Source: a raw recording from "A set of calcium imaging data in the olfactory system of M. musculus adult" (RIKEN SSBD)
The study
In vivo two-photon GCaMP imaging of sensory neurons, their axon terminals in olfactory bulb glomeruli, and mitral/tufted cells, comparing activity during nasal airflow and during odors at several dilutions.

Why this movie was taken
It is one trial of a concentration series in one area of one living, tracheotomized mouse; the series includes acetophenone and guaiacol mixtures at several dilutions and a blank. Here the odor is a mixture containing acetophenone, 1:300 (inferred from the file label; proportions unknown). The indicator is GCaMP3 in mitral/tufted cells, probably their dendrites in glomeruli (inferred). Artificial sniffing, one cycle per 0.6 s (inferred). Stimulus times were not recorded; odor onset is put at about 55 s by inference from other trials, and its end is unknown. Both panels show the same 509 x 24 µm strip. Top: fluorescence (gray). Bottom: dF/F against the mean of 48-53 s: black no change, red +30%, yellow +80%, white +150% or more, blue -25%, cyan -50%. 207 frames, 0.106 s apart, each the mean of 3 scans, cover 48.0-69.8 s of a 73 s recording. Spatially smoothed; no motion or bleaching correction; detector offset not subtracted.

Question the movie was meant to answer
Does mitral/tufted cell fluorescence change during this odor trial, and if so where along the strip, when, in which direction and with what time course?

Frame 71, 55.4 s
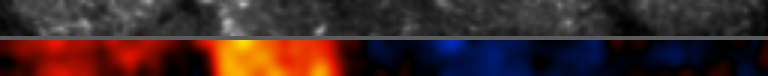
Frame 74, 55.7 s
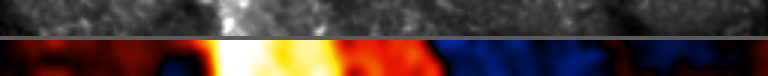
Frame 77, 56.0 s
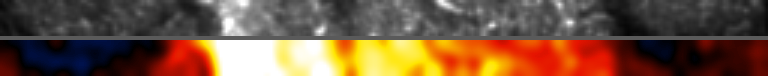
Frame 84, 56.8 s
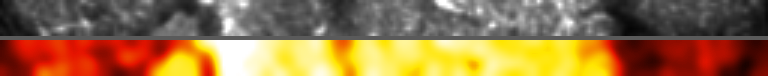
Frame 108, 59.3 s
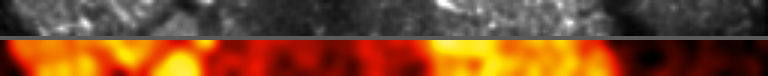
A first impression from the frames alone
Two neighbouring glomeruli start together, fall silent during probable odor, then reactivate more than 3 s apart. Seen in frames: the two onsets at 55.4-55.5 s are about 0.1 s apart. Both decline to baseline by about 60 s, the first slightly ahead. Both then lie below the mean, but the first returns at 62.6 s and the second only at about 66 s, inside the same borders. Inference: simple depolarization block released by falling odor would probably free the more sensitive glomerulus last. The observed order, first in, first out, first back, therefore suggests glomerulus-specific recovery times or inhibition. Odor timing is inferred and this is one trial.

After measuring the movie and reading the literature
Two smell units fall silent, then fire again
In one mouse's olfactory bulb, two neighbouring glomeruli fired when odor arrived, fell silent and fired again seconds later, and which one came back first differed between two odor mixtures, each tested once.

What could not be tested comes first: there is no odor trace, no imaging of sensory terminals, no drug and no repeat trial, so the mechanism is open.

Two neighbouring glomeruli in one mouse's olfactory bulb, seen through calcium in mitral/tufted cells, react to an acetophenone mixture at 1:300 within one frame of each other (55.42 and 55.53 s), fall to baseline by about 61 s, and become active again inside the same borders, the first at about 62.5 s and the second at about 66.5 s. Unsmoothed traces agree (62.63 and 66.34 s). Motion, focus, saturation and averaging do not explain it. The second glomerulus even loses its resting sniff rhythm while silent; the first is silent only briefly.

Two details change. The first glomerulus leads the fall at half-height, but not at baseline. And odor probably ended at about 61.2 s, because in the blank another glomerulus bursts at 55.2 and 61.25 s (inferred). The returns are then after odor.

Across 4 odor trials there are 8 cases. Activity was near or below baseline while odor probably still flowed in 5 of 8; of these, 2 returned firmly (both in this movie), 2 rose weakly at the end of the record and 1 did not return. The other four glomeruli gave 0 of 16. The blank gave none.

The first reader inferred glomerulus-specific recovery times or inhibition. Fixed recovery times are contradicted: with the guaiacol mixture at 1:300 the second glomerulus is back at about 63 s while the first stays below baseline until 69 s. That is one reversal between single trials. The stronger dose gave more or longer silence in both glomeruli for both mixtures. Inhibition is not excluded: release from the imaged neighbours A or C alone does not fit, but unimaged or local inhibition might.

I favour over-drive, with activity resuming as drive decays, at about 0.5. Against it, the order of falling does not clearly predict the order of return, the second glomerulus's trough in the guaiacol 1:300 trial falls at odor end and may be an offset dip, and glomerulus C is strongly driven without collapsing.

The nearest paper opened, PMC13066794, reports post-odor responses lasting seconds in such glomeruli, but with ON responders suppressed afterwards. Non-monotonic glomeruli (PMC11908152) and spike inactivation at high concentration (PMC6045664) are also known. What may be new is the same glomerulus going on, silent and on again with odor-dependent order. The probable source (Iwata et al. 2017) could not be read.

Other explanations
1. Fixed glomerulus-specific recovery times (first reader). For: different delays in Acp300, and G1 also first in Acp100. Against: G2 first in Gua300, and G1's delay changes by about 6 s between Acp300 and Acp100. One reversal, one trial each. About 0.05.
2. Inhibition during odor, or its release (rebound), including the first reader's 'or inhibition'. For: below-baseline signal with sniff locking lost; G1's return in Acp300 starts 0.5 s after C's fall (62.4 vs 61.9 s), and G1's in Gua2700 at 62.1 s; D bursts at odor end in both Acp trials; inhibition is favoured in PMC13066794 and PMC11908152. Against: C falls at the same time in Acp100 and Gua300 while G1 stays silent 6-7 s more; A is near its peak when G1 returns in Acp300. This speaks only against A or C alone; unimaged glomeruli and slow local inhibition are not excluded. About 0.3.
3. The odor itself falls and rises, or air flow changes. Against: A and C stay active, the sniff rhythm continues, G1 and G2 differ. About 0.04.
4. Motion, focus, bleaching, averaging or display. Against: checks. About 0.01.
5. Spontaneous slow fluctuation. Resting G1 wanders by -0.2 to +0.35, so it could produce the late G1 rises in Acp100 and Gua300, but not the Acp300 returns (2.5 and 0.75 at the end). About 0.1 overall.

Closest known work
NEAREST: PMC13066794 (opened by passages; post-odor dynamics in mouse and locust, 2026): mitral/tufted glomerular imaging, acetophenone among the odors; OFF responses persist for seconds and are anticorrelated with ON responses. Same: post-odor activity and suppression. Differs: there ON responders are suppressed afterwards; here the same glomerulus goes on, silent, on again. It says concentration and mixture dependence remain to be tested. Left as new, at most: return of the same glomerulus seconds later, with delay differing by dose and order differing between two mixtures.
PMC11908152 (opened by passages): mitral/tufted glomeruli whose response rises then falls with concentration, more so when sensitive. Differs: peak amplitude during odor, drop not a rapid adaptation, no return order in the passages read.
PMC6045664 (opened by passages): argues that Ano2 limits spikes at high odor concentration through depolarization-induced Na+ channel inactivation. Candidate mechanism only.
PMC8059884 (opened by passages): glutamate input shows adapting and suppressive courses that vary with odor and concentration and match mitral/tufted calcium; makes an input origin possible. No delayed re-firing in the passages read.
PMC5517565 (opened by passages): input-output comparison across concentrations; nothing on this found.
Patterson et al. 2013 (odor afterimage): reference title only; not read.

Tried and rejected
Image shift, duplicate frames, saturation, focus. Release from glomerulus A or C alone. A fixed recovery time per glomerulus. Falling order as a clean predictor of return order: failed, it depends on the level chosen in Acp300 and is tied at 10% there and in Acp100. Extension to all glomeruli: tested and failed, 0 of 16 cases in A, B, C and D. Light spill from G1 as the whole of G2's return: in Acp300 G2 stays at -0.34 while G1 is at +1.46 (63-65.5 s). PMC3767526 and PMC2278436 were guessed from memory and are not in the open collection.

